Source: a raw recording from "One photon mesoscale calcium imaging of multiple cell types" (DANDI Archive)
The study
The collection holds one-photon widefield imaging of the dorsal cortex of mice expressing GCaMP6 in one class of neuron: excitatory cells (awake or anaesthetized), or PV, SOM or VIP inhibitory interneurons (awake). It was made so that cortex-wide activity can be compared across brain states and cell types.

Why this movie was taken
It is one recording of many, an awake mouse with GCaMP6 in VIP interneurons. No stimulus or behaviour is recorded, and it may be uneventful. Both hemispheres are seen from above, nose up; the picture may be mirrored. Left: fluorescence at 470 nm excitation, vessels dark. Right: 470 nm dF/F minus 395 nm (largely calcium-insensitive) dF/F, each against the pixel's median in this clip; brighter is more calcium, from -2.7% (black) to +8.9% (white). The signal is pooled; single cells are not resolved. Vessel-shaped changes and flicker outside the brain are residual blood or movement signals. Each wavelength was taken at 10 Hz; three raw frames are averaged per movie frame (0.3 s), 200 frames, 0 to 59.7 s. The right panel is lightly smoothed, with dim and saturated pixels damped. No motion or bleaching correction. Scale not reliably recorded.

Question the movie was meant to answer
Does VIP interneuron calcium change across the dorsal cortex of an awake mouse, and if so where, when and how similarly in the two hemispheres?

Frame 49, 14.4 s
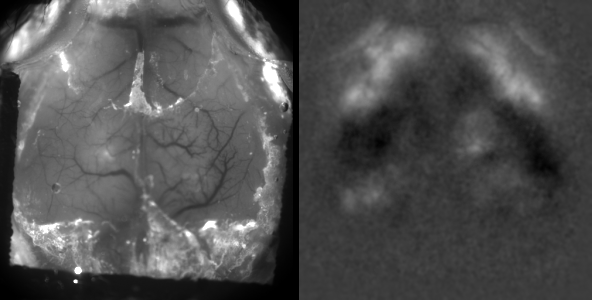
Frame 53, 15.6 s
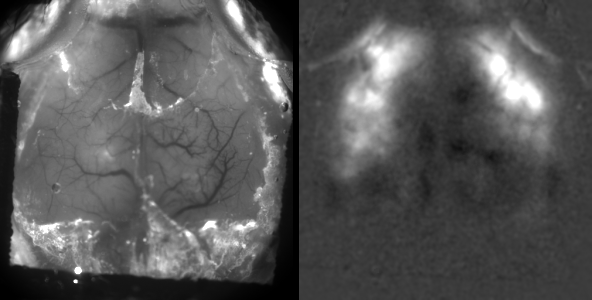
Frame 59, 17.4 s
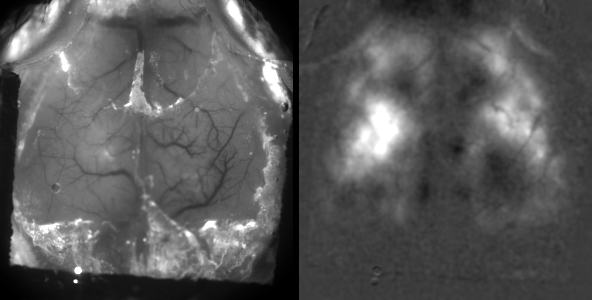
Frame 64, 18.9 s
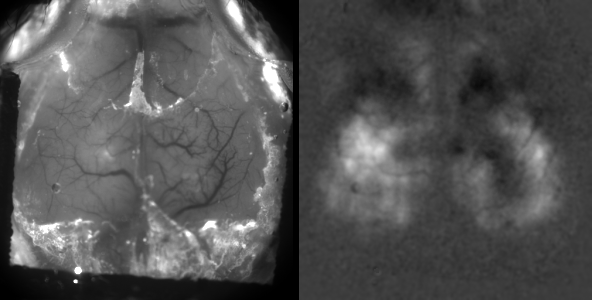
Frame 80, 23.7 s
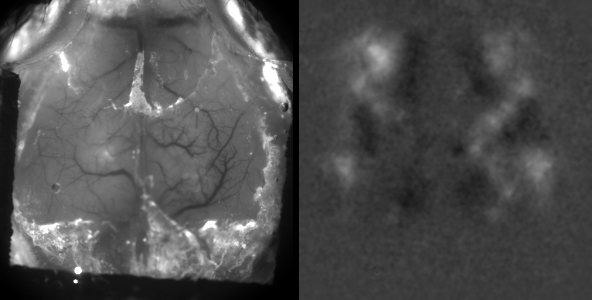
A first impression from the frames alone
Thin lines at the anterior margins accompany fronto-lateral bands more clearly than other layouts, and may mark movement. Seen: margin lines appear with frontal bands at 14.4, 15.6-17.4, 25.5, 47.7 and 49.8 s, and are much weaker or absent with the strong activations at 28.8, 35.7 and 51.9 s. Lines outside responsive cortex cannot easily be VIP calcium and suggest slight displacement or tissue deformation. Inference: they could serve as a movement readout in a recording without behaviour, linking the bands, but not the other layouts, to facial or head movement. The same link means movement may inflate part of the band signal.

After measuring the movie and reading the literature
Bright edge lines copy nearby cortex, not movement
In this one recording, thin bright lines just outside the front of the brain rise and fall with the frontal cortex beside them while almost no movement can be measured, so they are probably brain glow redirected by an edge and do not work as a movement sensor.

The first reader saw thin bright lines beyond the anterior cortex whenever the fronto-lateral bands lit up, and suspected movement. The lines are present at every frame named and absent or slightly negative at 28.8, 35.7 and 51.9 s. The movement reading is not supported. The physical cause is untested; registration of raw two-wavelength frames could not be run.

Seen. Both lines (2 of 2) behave as a scaled copy of the cortex beside them: r 0.97 with anterior-frontal signal at zero lag, gain about 0.22, rising and falling with it, 0.95 without the large event, against a shift-null maximum of 0.30. It holds in the unsmoothed raw 470 nm panel with flanks on both sides. All 6 line segments match cortex best on their own side. Of 34 peaks in other regions with quiet frontal cortex, none carried a line. So the selectivity for 'bands' follows from where activity is. At 44.4 s the band is clear but its anterior part, and the left line, are weak. One of 9 small line peaks had no frontal partner.

Movement was measured. Whole-field displacement ranged over 0.04 px, with injected shifts about three quarters recovered; it predicts at most 0.14% where 1.7% is seen. At 15.6 s the 470 nm line rises 2.6-3.2% and the reconstructed 395 nm signal 0.2%. Truly displaced edges in PV05 split 51:49 between signs; here all line pixels agree in sign. Fur movement crosses threshold at 2 of 9 line peaks, one marginally, and in the 3 frames where fur moves while frontal cortex is quiet the lines are dark.

Against this reading: the largest line event does overlap real movement, in frames 50-66. Line and dy correlate at -0.46, local left-edge fits at 0.69 (confounded), and the 395 nm line contrast there is 15-20% of the 470 nm one, so a small movement contribution in that event is not excluded. One coincidence cannot make the lines a movement readout. Subtle facial movement that leaves fur and skull still was not testable.

Inferred. Light from active frontal cortex is probably redirected at a rim of coating, bone or tissue (about 70%); indicator-bearing tissue beneath that rim is the main alternative (about 25%). One edge in anaesthetised SLC10 follows cortex at r 0.91-0.92 across a dark gap, but its reference is noisy. The anterior lines were not seen in the other five movies.

The record is silent and the probable source paper could not be opened. Lateral spread of widefield light is established (PMC7647397). What remains is a caution for this preparation: some pixels outside the brain carry cortical calcium signal that reference subtraction keeps.

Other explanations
A. Displacement or deformation makes the lines: about 4%. For: overlap with movement at frames 50-66, dy r -0.46, local left fit r 0.69, small 395 nm contrast. Against: size, single sign, zero lag, 7 of 9 line peaks without fur movement. It may add a little (up to about 0.3 points on the left) in the large event.
B. Indicator-bearing tissue seen directly beneath the rim (lateral or orbital frontal cortex, olfactory bulb margin): about 25%. For: 470-nm-specific, outermost left segment matches its cortex less well (r 0.86). Against: thin ridge along an edge that reaches the dark frame corner. Not separable here.
C. Blood-volume residual: about 3%. For: line shape. Against: zero lag, 395 nm nearly flat.
D. Rendering: about 1%. Against: present in the unsmoothed 470 nm panel with two-sided flanks.
E. Bands inflated by movement: not supported away from frames 50-66; within them a small contribution is not excluded. Registration of the raw frames, the first reader's own test, could not be run (no separate 395 nm frames); displacement regression was the substitute.

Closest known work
Nearest opened: PMC7647397 (Waters 2020): simulation and beads show widefield fluorescence spreads laterally by about 1 mm or more, so a pixel reports neighbouring tissue. Same principle; left over here is only one example of thin ridges on a preparation edge that copy cortex.
PMC8608657 (opened): removes mainly haemodynamic artefact components chosen by eye; no calcium-following edges in the passages read.
PMC10764905 (opened): same imaging scheme; no edge lines in the passages read.
PMC9683790 (opened): VIP cells recruited across dorsal cortex by reward and punishment, weakly by locomotion; two-photon and photometry.
PMC12119086, PMC11177117 (not opened; openings only): blood contamination; shielded illumination.

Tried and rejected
Local displacement with a brightness nuisance term is confounded. Movement energy of fur and corners has r 0.45 with the line over the clip, but -0.06 without frames 47-67: one event, not a repeating link. An apparent 1.2 s lead of frontal signal over movement rests on that event and is not claimed. ME threshold crossings occur in 13% of 7-frame windows outside the event, so 1 of 8 remaining line peaks is chance level. First panel-offset check failed (NaN); alignment rests on overlays. Three raw frames are averaged per 0.3 s, so fast back-and-forth movement could be missed; it would blur edges with mixed signs rather than give a sustained one-signed 2% rise (inference). The median baseline sets where zero lies but not the correlations; only 600 of 2089 raw frames were seen. No depth is resolved, hence rival B.

